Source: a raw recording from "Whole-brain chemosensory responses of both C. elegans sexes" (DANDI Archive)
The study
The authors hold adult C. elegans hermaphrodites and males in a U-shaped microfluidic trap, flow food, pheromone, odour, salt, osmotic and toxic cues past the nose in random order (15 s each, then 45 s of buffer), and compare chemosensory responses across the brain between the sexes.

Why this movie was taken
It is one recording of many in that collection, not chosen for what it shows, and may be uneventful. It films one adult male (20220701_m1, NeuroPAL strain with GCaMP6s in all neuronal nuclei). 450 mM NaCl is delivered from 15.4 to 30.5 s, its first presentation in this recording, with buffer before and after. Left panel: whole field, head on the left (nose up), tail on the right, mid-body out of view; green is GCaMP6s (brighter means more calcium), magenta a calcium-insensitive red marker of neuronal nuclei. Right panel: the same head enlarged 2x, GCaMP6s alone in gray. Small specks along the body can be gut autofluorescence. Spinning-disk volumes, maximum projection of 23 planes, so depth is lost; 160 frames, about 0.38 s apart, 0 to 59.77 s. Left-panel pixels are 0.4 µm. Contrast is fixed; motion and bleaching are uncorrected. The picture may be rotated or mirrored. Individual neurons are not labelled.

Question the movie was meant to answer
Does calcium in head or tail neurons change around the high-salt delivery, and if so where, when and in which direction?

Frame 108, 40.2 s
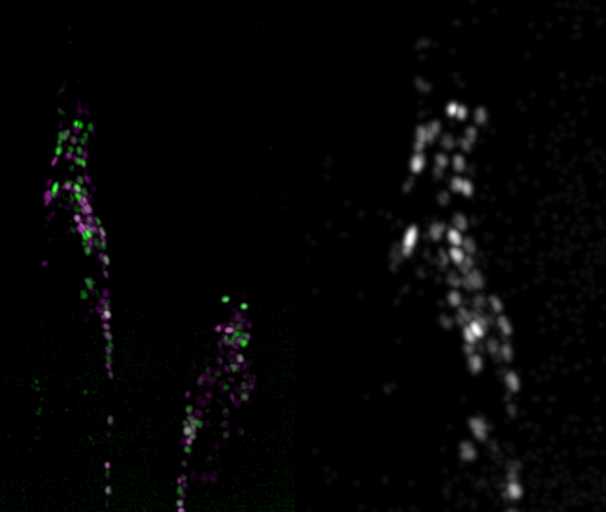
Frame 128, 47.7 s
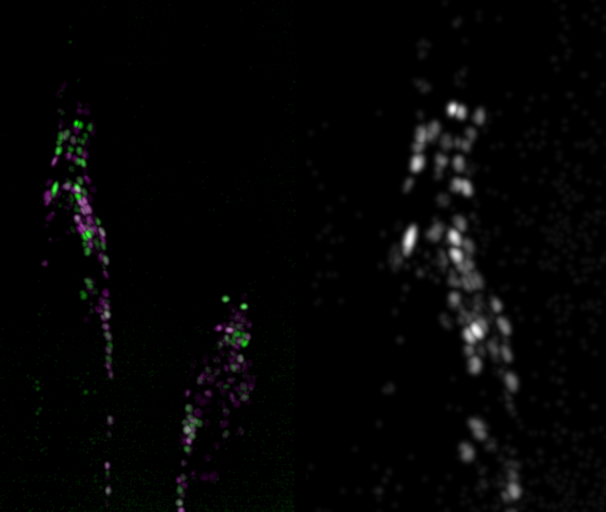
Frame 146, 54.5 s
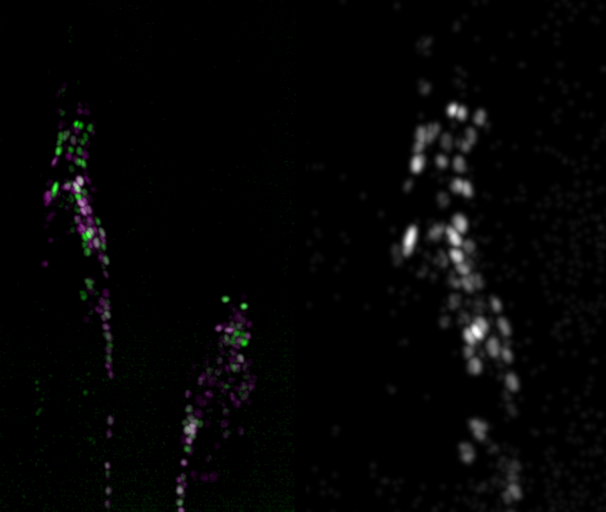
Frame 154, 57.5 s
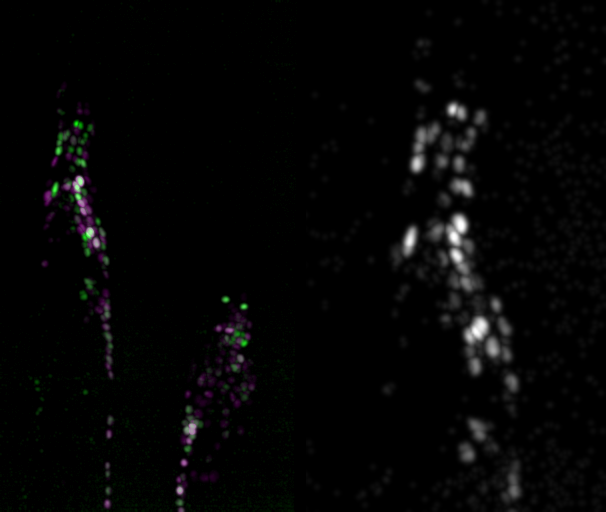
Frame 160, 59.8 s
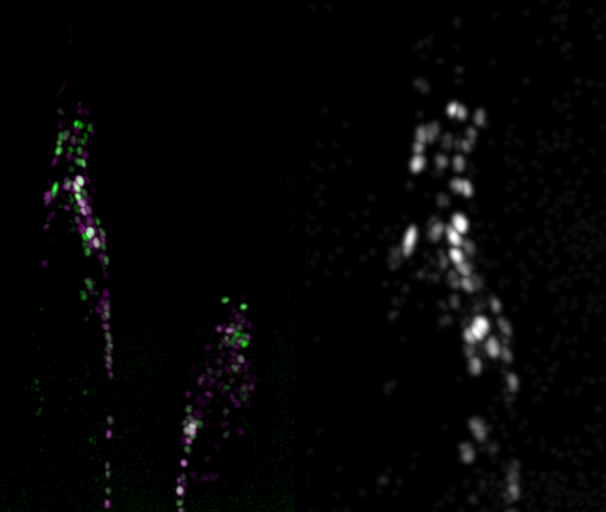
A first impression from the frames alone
Late, sustained, body-wide switch with opposed neuron groups, about 22 s after salt removal. The frames show nuclei at both ends of the body brightening from about 53 s and holding to the end, while other head and cord nuclei dim. This is the largest change in the movie and no cue changes then. In other work, backward and forward command groups are opposed and long-lasting, so entry into a backward motor state is a reasonable inference. It starts in the fixed buffer period, so it is either spontaneous or a delayed influence of salt.

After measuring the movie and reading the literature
A head-to-tail nerve-activity switch, probably spontaneous
About 23 seconds after salt was washed away from one male worm, 18 of 110 measured nerve-cell spots in head, cord and tail brightened while 20 faded, mostly in head and cord; this resembles a known switch between forward and backward command states, and one event cannot show that salt caused it.

The late event is real, but it is one event in one worm and its cause is untested. At about 53 s, some 23 s after salt left, 18 of 110 measurable spots rose and 20 fell in the magenta channel. In green, the channel said to be GCaMP, 13 rose and 17 fell of 92. Of movers bright enough in green, 36 of 37 changed in the same direction in both. Head rises, head falls and tail rises exceed eight earlier windows in both channels; tail falls do not. 'Opposed groups' therefore holds for head and anterior cord, while the tail adds mainly rises. Most onsets fall between 53 and 54.6 s and the changes are graded. Global motion is below a pixel; local motion is left open for two fallers. Depth projection may merge cells, so these are spots, not proven neurons, and the excerpt shows only seven seconds of the new state.

The likely biology is a flip between forward and backward command states. Whole-nervous-system recordings of immobilised hermaphrodites show such opposed states reaching ventral cord and tail (the nearest known result). What would be new is one unnamed male example. Backward direction and names such as AVA or A-type neurons are inference; the NeuroPAL volume was not available.

Salt is not shown to matter. Four of five other movies, none with salt, show opposed switches in magenta, each with at least one centred before the cue. At the same criterion green shows this in only one of five, so the comparison leans on magenta reporting calcium. The one other salt male shows no switch at this delay. In favour of a delayed effect, a published study finds command neurons depend on stimuli tens of seconds earlier, and the fallers' decline steepened after salt, although they were selected for falling.

A caution follows for the channels. Magenta is described as calcium-insensitive, yet it had the larger fold change in 140 of 185 movers that were clear of the green display floor, across six movies. Three nuclei at food onset show clean magenta responses with weak green ones. Against this, 45 of 185 change more in green, dim-green movers split evenly (76 of 151), and slopes vary between nuclei. Exchanged or mislabelled channels are likelier than leakage, but only the raw metadata can decide. The switch itself appears in both.

In sum, this is an ordinary, known kind of event in a male, with a useful warning about the display. Full-length traces with cell names would test the remaining salt idea.

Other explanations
1) Delayed influence of salt, about 15-20%; untested. For: command neurons in another study depend on stimulus changes tens of seconds earlier. The fallers' decline steepened: median slope -0.0016/s before salt, -0.0027/s during, -0.0081/s after. But these 20 were chosen because they fell later, which biases this. Against: 0 of 1 other salt movies repeats the delay; 4 of 4 switching worms also switch before their cue (magenta).
2) Motion or focus, under 5% for the whole event. Sub-pixel global shift; 5-fold or larger rises beside falling neighbours; 3x3-micrometre sums rise 2.6 to 6.1-fold in green for six risers. Local motion is not excluded for two fallers.
3) Channel assignment: magenta carries the main calcium signal and green mostly static label plus some calcium, about 75%. For: fold change larger in magenta in 140 of 185 movers bright enough in green (all six movies); median green-on-magenta slope 0.044-0.062 in six movies; three food-onset nuclei in rec_16066945 respond several-fold in magenta, weakly in green. Against: where green is dim, magenta is larger in only 76 of 151 (noise and display floor affect these); 45 of 185 clear movers have the larger change in green; 2 change in green only, 5 in magenta only; slopes vary (IQR 0.015-0.067 in rec_16066985); some flat-magenta nuclei vary in green (CV up to 0.28 there). Leakage of a calcium signal into red is the alternative. Raw channel metadata would decide.
4) Another coordinated state (arousal, defecation or male copulatory programme), about 10%; untested without cell names.

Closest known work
Nearest: PMC7014571 (opened, passages): whole-nervous-system imaging of immobilised adult hermaphrodites (n = 5), with forward/reverse command dynamics from head ganglia to ventral cord and tail. Same: slow opposed switching reaching the cord without movement. Differs: hermaphrodites, named cells, no salt. Left as new: one unnamed example in a male, and only if the paper behind this dataset or another has not shown it.
PMC13661047 (opened, passages): head imaging with NeuroPAL-GCaMP6s; AVA and RME anti-correlated and bistable, responses tens of seconds after bacterial changes. Differs: bacteria not salt, head only.
PMC6624016 (opened, passages): model of immobilised head recordings predicting command switches up to 30 s ahead. Differs: head only, no cue test.
PMC8439659 (abstract only): population activity during movement, AVA transients in backward movement.

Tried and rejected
Motion: global shift and centroids; rejected for the event, left open for two fallers. Repeated or spliced frames: none, and the change is graded. Bleaching: slow and one-directional in totals; cannot make the rises, but contributes to slow falls, one reason tail falls are not claimed.
Projection and excerpt: maximum projection can merge nuclei at different depths and spread a bright riser into a neighbour (e.g. 76,188 beside 80,181), so counts are of spots, not proven single cells; requiring 5 px spacing left N at 110. Projection could not by itself make synchronous opposite changes. The 60 s excerpt hides duration and recurrence, and the clip was not chosen for this event. Three-frame or eight-frame averaging blurs onsets by up to a few seconds only in calls that used it; a check onsets are unaveraged in time.
Cue-locked search: counts near its own null at most edges, so no general salt response is claimed; the nucleus at xy 72,140 (rise 0.81 of its mean at salt onset) is a lead only.
Superseded: magenta values in checks assumed a maximum of 255; it is 165.

